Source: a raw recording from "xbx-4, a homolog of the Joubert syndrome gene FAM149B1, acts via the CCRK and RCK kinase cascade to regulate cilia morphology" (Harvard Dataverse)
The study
XBX-4 is the worm homolog of the Joubert syndrome protein FAM149B1. The authors filmed GFP-tagged XBX-4 in sensory cilia of live worms, wild type or mutant for dyf-18 (the worm CCRK kinase), in AWA, amphid and phasmid neurons, and made kymographs.

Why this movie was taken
It is one of several wild-type AWA recordings made to look for and measure particle movement. The deposit keeps all recordings, including ones filed as not moving or discarded, so movement should not be assumed. It shows a live wild-type head, imaged at the cilia of the AWA olfactory neuron. Grey is XBX-4::GFP (488 nm), from a gpa-4-derived AWA promoter (inferred from the file name); dendrites and autofluorescence may also appear. One single-plane field, 512 x 512 px, 0.133 µm per pixel; 228 frames, 0.262 s apart, 0 to 59.6 s. Each frame averages 3 raw frames taken 87.5 ms apart; smoothed, fixed contrast, gamma 0.5, no bleach correction; the brightest spots may clip. No stimulus is recorded; age, immobilisation and orientation are unknown. The stack was probably motion-aligned, so shifting black edges and whole-image jumps or rotations can be artefacts.

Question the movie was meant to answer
Where is XBX-4::GFP in wild-type AWA cilia, and does any of it move along them, in which direction and how fast?

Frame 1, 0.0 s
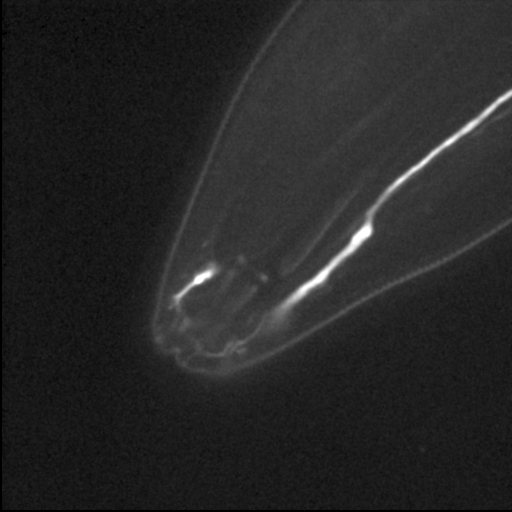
The system is the AWA olfactory neuron, which sends a dendrite to the nose and ends it in a sensory cilium. In other work, AWA cilia carry odorant receptors such as ODR-10, which detects diacetyl. The cilium has one base, a middle segment of about 1.2 µm and then up to 80 branches [PMC3965213]. Kinesin-2 motors carry intraflagellar transport (IFT) cargo toward the tip and dynein returns it. XBX-4 acts through DYF-18, the worm CCRK kinase [PMC9391949], part of a cascade that limits cilium length. The recording asks whether XBX-4 travels with this machinery, stays in place or diffuses.

At the start, XBX-4::GFP fills the near-side dendrite, which swells about 27 µm behind the nose and runs on, thick and bright, for roughly 15 µm more. By electron microscopy the bases of amphid channel cilia lie only about 9 to 13 µm from the nose [PMC3965213], so the swelling is probably a dendritic varicosity and the stretch ahead, with its brighter patch, still mostly dendrite. The ciliary base probably lies near the blurred forward end, about 11 µm from the nose and partly out of focus. A short bright segment across the mouth is probably the contralateral AWA ending: its brightest part, about 13 µm from the nose, is where a ciliary base should be. Faint lines near the lips could be fine branches or autofluorescent cuticle. A single frame cannot reveal movement.

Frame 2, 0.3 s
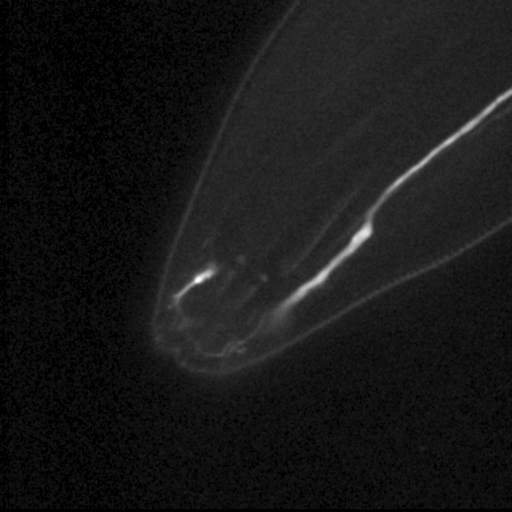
XBX-4::GFP keeps the same distribution in the AWA ending over this quarter second, with no resolvable transport. The dendrite, its swelling and the bright stretch ahead all dim together, but so do the cuticle and the background outside the worm, so this is a change in imaging rather than protein leaving the neuron.

The dimmer view reduces the clipping that limited the first comparison. The dendritic swelling is still brighter than the dendrite behind it, though it is also thicker, so more signal there need not mean a higher XBX-4 concentration. The patch farther forward holds its place. Across the mouth, the contralateral ending keeps an especially bright spot, probably XBX-4 at the ciliary base, although better focus could also contribute.

This does not exclude transport: at roughly 1 µm/s, typical of IFT, a particle would advance only about two camera pixels between these frames, easily hidden in so bright a process.

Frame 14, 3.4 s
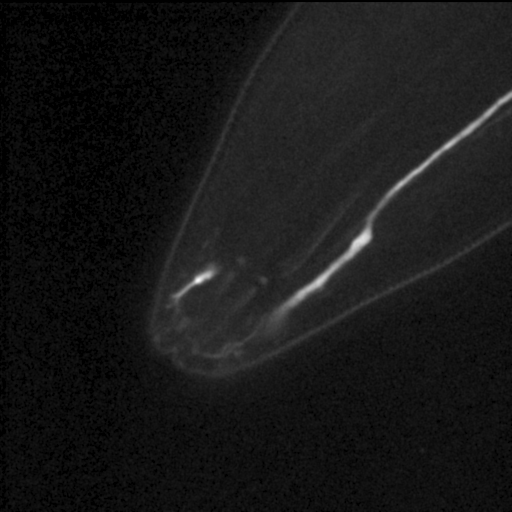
XBX-4 keeps its distribution in the AWA ending over these three seconds: the dendritic swelling, the patch farther forward and the bright spot in the contralateral ending all persist. The swelling shifts by about 0.7 µm, but the forward patch moves the same way by about half a micron and nearly keeps its spacing from the swelling, about 8.5 µm. This is a small movement of the head or residual alignment error, not protein travelling along the neuron.

The interval is now long enough to be informative. At about 1 µm/s a particle would have covered about 3 µm, so the forward patch is not one packet of cargo carrying XBX-4. It is more likely a standing pool or a thicker stretch. Faint cargo could still cross this bright process, and continuous exchange could leave its profile unchanged, so stable pools do not show that the individual molecules are immobile.

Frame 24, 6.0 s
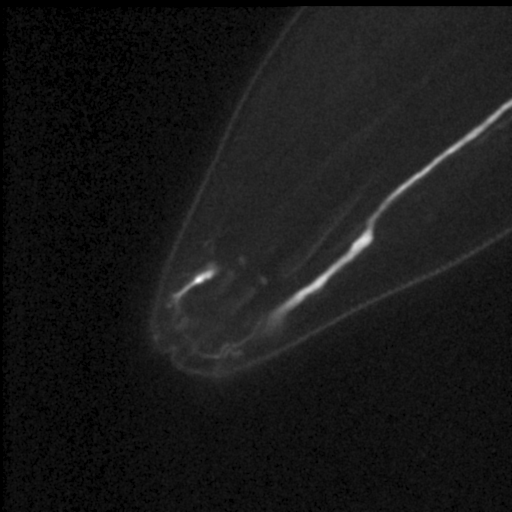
XBX-4 keeps the same steady-state distribution in the AWA ending: the dendritic swelling, the forward patch and the bright spot in the contralateral ending all hold their places. No separate particle can be followed leaving the swelling or passing the patch. The dendrite behind the swelling swings by about a micron at the field edge and the body wall swings with it, while the nose barely moves, so the head has tilted slightly or the alignment has rotated the image; the neuron is not remodelling.

Over these 2.6 s cargo moving at about 1 µm/s would have advanced some 2.6 µm, so the persisting patch again looks like a standing pool or thicker stretch. The dendrite carries slightly brighter stretches, but none becomes a distinct travelling punctum. This would fit a largely soluble or diffusely distributed XBX-4 pool, which could mask a small transported fraction, so transport remains unproven rather than excluded.

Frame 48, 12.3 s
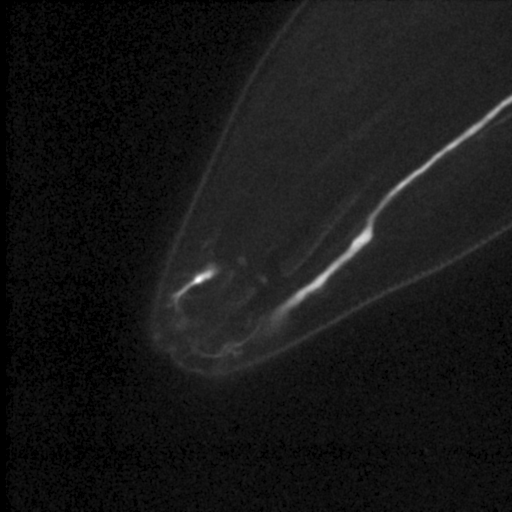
The AWA neuron holds its XBX-4 distribution for another six seconds while the head tilts a little further and relaxes. The dendrite swings out until about 8 s and returns with the body wall. Meanwhile the front part of the near-side process and its patch brighten together and fade again without a moving front, as expected if they pass through better focus. The dendritic swelling, the patch and the contralateral bright spot stay where they were. Cargo at about 1 µm/s would have covered about 6 µm, yet neither swelling nor patch advances, splits or visibly drains. That strengthens the case for standing pools or thicker stretches, kept in place by retention or balanced exchange.

The dendrite narrows and dims just before it bends into the swelling, and this neck also persists. It is probably a real constriction, although a local tilt out of focus could look similar. No bright packet stands out there, where a thin, unsaturated process should make one easier to see. This again fits XBX-4 spread mainly diffusely through the dendrite, but weak or brief cargo could still be missed.

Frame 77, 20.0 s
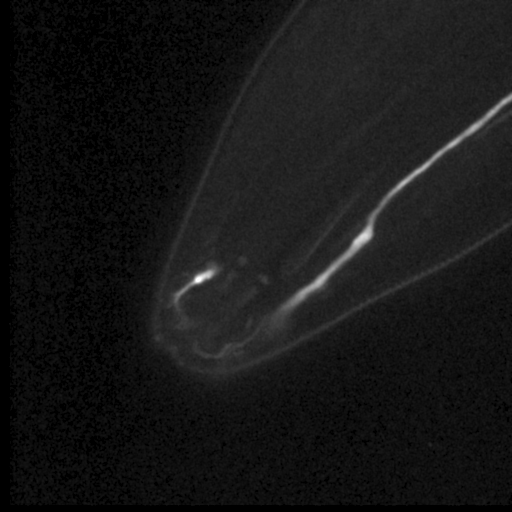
Both AWA endings keep their main XBX-4 pools for another 7.7 seconds, and the contralateral cilium becomes easier to follow. From its bright spot, probably the ciliary base, a fine process tapers and hooks toward the lips, clearer from about 17 s. On the near side, a faint, wavy process runs from the blurred forward end of the bright segment around the front of the nose, as it has throughout. Their apparent continuity with the two endings favours fine ciliary branches over the autofluorescent cuticle considered at the start, and suggests that a little XBX-4 reaches far forward. AWA cilia are known to spread branches into the neighbouring lips in this way [PMC3965213].

The hook's clearer outline probably comes from a slight change in focus or head tilt rather than growth or arriving protein, because the faint detail around the mouth also changes. No discrete particle can be followed along either branch. In the distal dendrite ahead of the swelling, however, the head is still enough to compare many frames, and very faint fluctuations in XBX-4 tend to shift toward the nose at about 1 µm/s. This suggests that a small part is carried forward beneath the stable pool.

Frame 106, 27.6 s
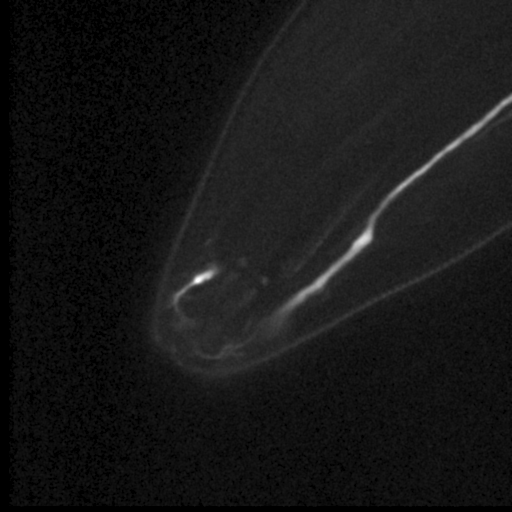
Both AWA endings maintain their XBX-4 distribution for another 7.6 seconds, long enough for cargo at about 1 µm/s to travel nearly the whole distance from the dendritic swelling to the forward patch. Yet both of these, the thin dendritic neck and the contralateral bright spot stay in place, and no discrete packet can be followed between them. When all frames of this still period are compared, though, fluctuations of a few percent in the segment ahead of the swelling again drift toward the nose at about 1 to 1.2 µm/s, with no matching drift back. So most XBX-4 looks retained or diffuse, while a small fraction is probably moving forward.

The contralateral hook keeps its length and curve, so its earlier sharpening does not continue as growth and was probably a focus change. The wavy distal process on the near side becomes slightly fainter while the detail around the mouth also shifts, which suggests a small tilt rather than XBX-4 withdrawing. A faint speck behind the contralateral ending is clearer now, but it has no traceable path and is not evidence of transport.

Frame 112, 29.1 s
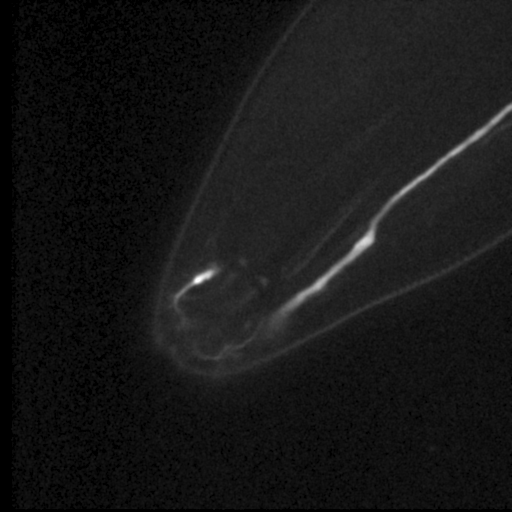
The AWA neuron keeps its standing XBX-4 pools while the head tilts. The dendrite swings by just over a micron at the field edge together with the body wall, whereas the dendritic swelling and forward patch barely move and keep their spacing. This is head motion or residual alignment, not neurite remodelling. Cargo at about 1 µm/s would advance only about 1.5 µm in this interval, and no separate packet can be followed.

The tilt changes which fine processes are in focus. On the near side, the wavy distal process can now be traced more continuously back toward the blurred end of the bright segment, where the ciliary base probably lies, strengthening its identity as an AWA ciliary branch containing some XBX-4. Meanwhile, the far part of the contralateral hook fades slightly. Such opposite changes across the nose fit a tilted focal plane better than XBX-4 entering one branch and leaving the other. The faint speck behind the contralateral ending also dims without following a path, so it still offers no evidence of transport.

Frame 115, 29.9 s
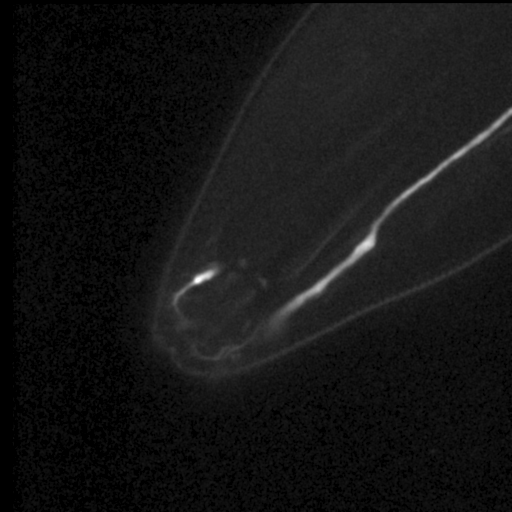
The AWA neuron holds its XBX-4 pools where they were while the head continues the same tilt. The dendrite and neighbouring body wall swing together by about 0.8 µm at the field edge, and the dendritic swelling moves about half as far. The contralateral ending stays put, but the recording appears to be aligned on it, so its stillness says little. The swing shared by neuron and body wall fits rotation of the head or of the alignment, not a change in the neuron.

The slightly brighter stretches in the dendrite shift only with the dendrite itself. They probably reflect small differences in thickness or focus rather than transported packets. At about 1 µm/s, cargo would advance only some 0.8 µm here, so this short interval is a weak test. Both distal branches remain visible with only slight changes in clarity, which again fits focus better than XBX-4 redistribution.

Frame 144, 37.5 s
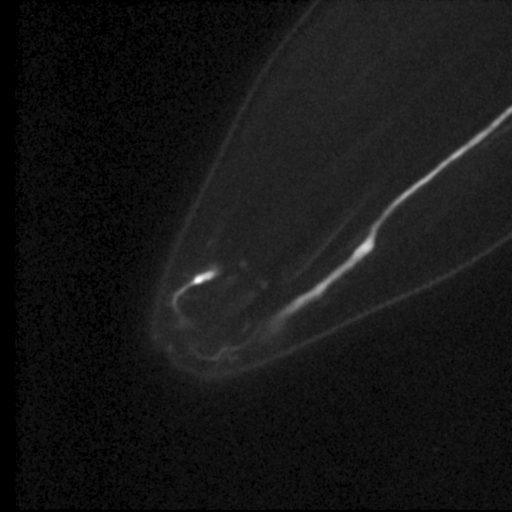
The head's tilt peaks near 32 s and then relaxes slowly, and the AWA neuron is carried along with its XBX-4 distribution unchanged: the dendritic swelling, forward patch, thin neck and contralateral bright spot all persist. Cargo at about 1 µm/s could cover most of the distance from swelling to patch in this time, yet no packet can be followed between them in either direction. The swelling and patch shift together by about half a micron early on, then settle, as expected from head motion or residual alignment.

The slightly brighter stretches in the dendrite keep their places and offer no evidence of cargo. The faint forward drift of XBX-4 fluctuations ahead of the swelling is weaker than before 28 s, so this stretch alone would not establish it. The far end of the near-side wavy branch fades while the contralateral hook keeps its shape. With the detail around the lips also changing, this is probably a focus effect rather than branch retraction or XBX-4 withdrawal.

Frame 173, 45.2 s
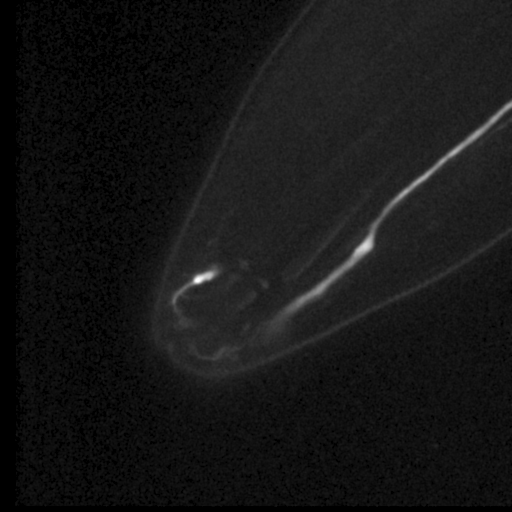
The AWA neuron keeps its XBX-4 distribution for another 7.7 seconds, with the dendritic swelling, thin neck and contralateral pool all in place. No single packet can be followed leaving the swelling or passing along the segment ahead, although cargo at about 1 µm/s could have covered nearly 8 µm. Taken over all frames of this slow period, faint fluctuations in that segment again drift toward the nose at about 1 to 1.4 µm/s, and those in the dendrite behind it do too. This fits a small transported fraction better than purely random flicker. The dendrite swings back by about 0.8 µm at the field edge together with the body wall, while the swelling barely moves, so the head or alignment is still relaxing.

The forward patch stands out slightly less, and the link from the bright segment to the near-side wavy branch fades while the branch itself blurs. The segment loses about a fifth of its signal while the dendrite behind loses less than a tenth, and neighbouring parts soften together without a moving front, so defocus is more likely than XBX-4 draining away. Some photobleaching adds to the dimming.

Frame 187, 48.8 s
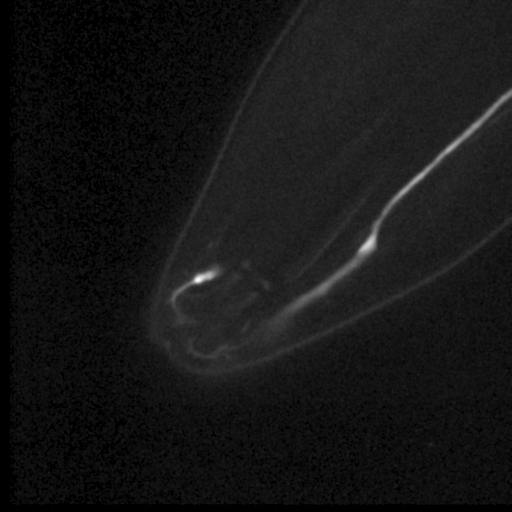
The worm's head tilts more sharply here, and the AWA neuron bends slightly at its swelling without visible remodelling. It stays nearly still until about 47.5 s. Over the next 1.3 s the dendrite swings about 1.2 µm along the field edge, the nearby body wall moves about a micron, and the swelling shifts about 0.4 µm. The dendrite turns two to three degrees one way and the segment ahead of the swelling about one degree the other, which straightens the neck. A purely rigid rotation of the image could not do this, so the head is probably bending, perhaps by a small muscle movement.

During the swing the segment ahead of the swelling loses about a third of its signal and its forward patch almost merges into it, while the dendrite behind does not dim. The change is abrupt, spans the whole segment and coincides with the tilt, so it is defocus rather than XBX-4 leaving. It also shows that the patch's prominence depends partly on focus, weakening the case for a discrete standing pool there. The swelling, contralateral bright spot and wavy distal branch persist. Cargo could have covered roughly 3.5 µm, but no packet can be followed, and the swing makes weak transport harder to exclude.

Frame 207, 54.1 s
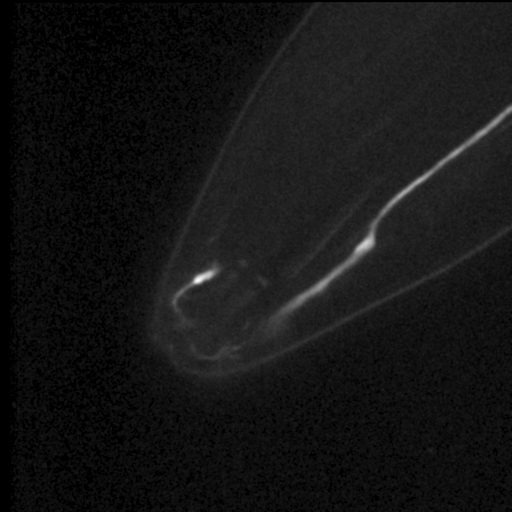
The worm's head flexes back and the AWA neuron bends with it, while its XBX-4 pools stay in place. Little moves until about 52 s. Over the next two seconds the dendrite swings about 2.5 µm along the field edge and the body wall about 1.3 µm, while the dendritic swelling shifts less than half a micron. The segment ahead of the swelling nearly keeps its angle while the dendrite turns by about five degrees, tightening the bend at the neck. A rigid alignment error could not do this, so real head movement, probably from muscle, is the best explanation for this swing.

The segment ahead of the swelling sharpens and regains its brightness during the same swing, and its forward patch becomes easier to see. The whole stretch recovers together with the head's position, with no front spreading along it, so this is refocusing rather than XBX-4 arriving. Cargo at about 1 µm/s could have covered about 5 µm, but no packet can be followed.

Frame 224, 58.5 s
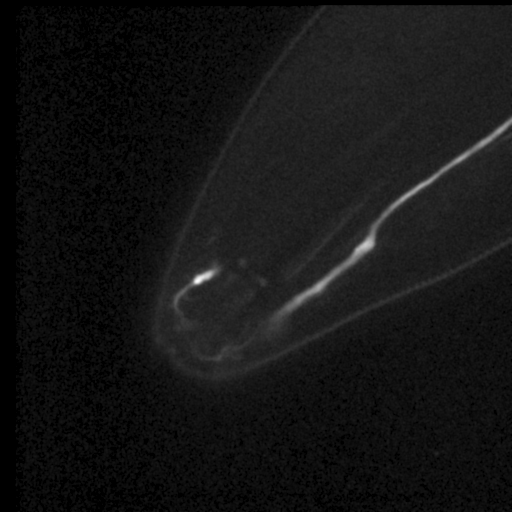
The worm's head completes the flex already under way and then holds still, with the AWA neuron's XBX-4 distribution unchanged. Most of the movement comes by 54.9 s and it ends soon after 55 s. Over the whole interval the dendrite shifts about 1.8 µm and the nearby body wall about 1.5 µm along the field edge, while the dendritic swelling hardly moves. The dendrite turns about three degrees while the segment ahead of the swelling keeps its angle, again favouring real bending of the head, probably by muscle, over a rigid alignment error.

The segment ahead of the swelling is now better resolved, and its forward patch appears as a small knob at a slight kink. Its fixed distance from the swelling, about 8.5 µm, supports a real local feature, such as a thickening, whose visibility varies with focus. This partly restores the case weakened at 48.8 s. The quiet period after the flex is a fairer test for transport: cargo could have covered about 3 µm, yet no packet can be followed. Mostly diffuse or retained XBX-4 remains the simplest reading, with weak transport possible beneath it.

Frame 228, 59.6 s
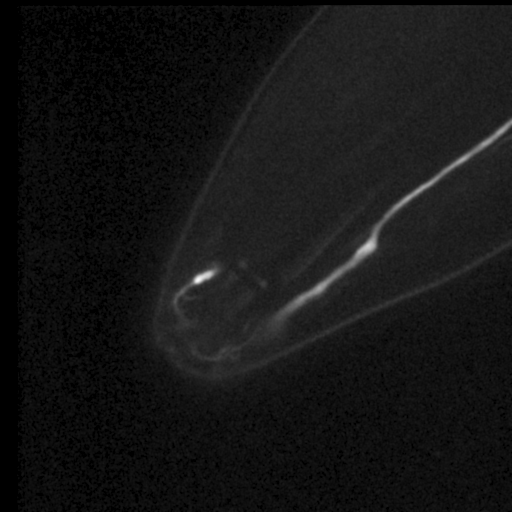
The AWA neuron finishes the minute with its XBX-4 distribution unchanged. The dendritic swelling shifts by up to about 0.4 µm, and the small knob ahead of it moves the same way, keeping their spacing near 8.5 µm, so this is slight head motion or alignment error. Cargo at about 1 µm/s would have advanced only about a micron, too little for a strong test on its own.

Near the bend of the contralateral hook, a faint short spur inside its curve, only hinted at before, now stands out. It is probably another fine AWA ciliary branch coming into better focus, since nothing is seen travelling into it, though it is too dim to be sure.

Across the recording, XBX-4 occupies the dendrite, its swelling and distal stretch, the probable ciliary bases and some fine ciliary branches. The whole neuron has lost about a quarter of its signal since the early frames, and the tissue autofluorescence has faded similarly, as photobleaching would do. No individual particle can be followed, but in still periods faint fluctuations in the distal dendrite drift toward the nose at about 1 to 1.4 µm/s. Mostly diffuse or retained protein with a small forward-moving fraction explains this best; photobleaching-recovery experiments would measure exchange.

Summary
The AWA olfactory neuron sends its dendrite to the nose and ends it in a sensory cilium, which in other work is highly branched, holds odorant receptors and is built by IFT. Throughout this minute, XBX-4::GFP occupies the near-side dendrite, a swelling beyond a narrow neck, and roughly 15 µm of bright process ahead of it. The swelling lies about 27 µm behind the nose, whereas bases of amphid channel cilia lie about 9 to 13 µm from it [PMC3965213], so this stretch is probably distal dendrite, with the ciliary base near its blurred forward end. The contralateral ending keeps a bright pool at about the expected depth of a ciliary base, with a fine hooked cilium ahead of it. The drop by 0.3 s includes the background, so it is an imaging change; later the signal fades by about a quarter, consistent with bleaching. Softening and sharpening of the distal stretch and branches, especially at 45.2, 48.8 and 54.1 s, accompany head tilts and fit defocus better than XBX-4 redistribution. The dendrite swings against the distal stretch at 47.5 to 49 s and back at about 52 to 55 s, probably because muscles flex the head. By 59.6 s the XBX-4 distribution is essentially unchanged.

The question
The movie answers partly. XBX-4::GFP is in the dendrite and its swelling (all frames), probably at the ciliary bases, and more weakly in thin ciliary branches (20.0, 29.1 and 59.6 s). Ciliary boundaries remain inferred without a second marker. No individual particle can be followed. Kymographs of all frames show fixed stripes, but beneath them fluctuations of a few percent drift toward the nose at about 1 to 1.4 µm/s. The drift has the same sign in all eye-steady periods compared for the stretch ahead of the swelling, and in most for the dendrite behind it; it has no backward counterpart and is absent from neighbouring tissue. This suggests weak forward transport, probably along the dendrite, but it is a statistical result without single tracks. In other worm sensory neurons, IFT proteins ride toward the ciliary base in dendrites at about 1.7 to 1.9 µm/s, probably by dynein [PMC11970479]. The same analysis found no drift in the dendrite of another wild-type recording, but clear streaks at about 1 to 1.2 µm/s in a thin process of a dyf-18 mutant. Movement inside this animal's cilia could not be measured: they are too dim or out of focus.

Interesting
1. Faint XBX-4 fluctuations drift forward in the distal dendrite (clearest from 9 to 28 s and 37 to 47 s). XBX-4 might travel to the cilium on vesicles with IFT proteins. I am moderately confident of the drift, less of its cause. Bleaching a short stretch of dendrite and watching single particles enter it, beside a labelled IFT protein, would test it.

2. The dendrite turns about five degrees while the stretch ahead of the swelling nearly keeps its angle (52 to 54.1 s), concentrating bending at the neck. Surrounding glia may hold the distal stretch near the nose. The relative turning is fairly certain; anchoring is a guess. Imaging glia during controlled head bending, then disrupting glial attachment, would test it.

3. The swelling and a small knob about 8.5 µm ahead of it hold their spacing all minute. They are probably dendritic thickenings, but one could be an unusually placed ciliary base. Co-labelling with transition-zone and membrane markers would tell, and would also show whether the dim distal branches exclude XBX-4 or are simply thin.

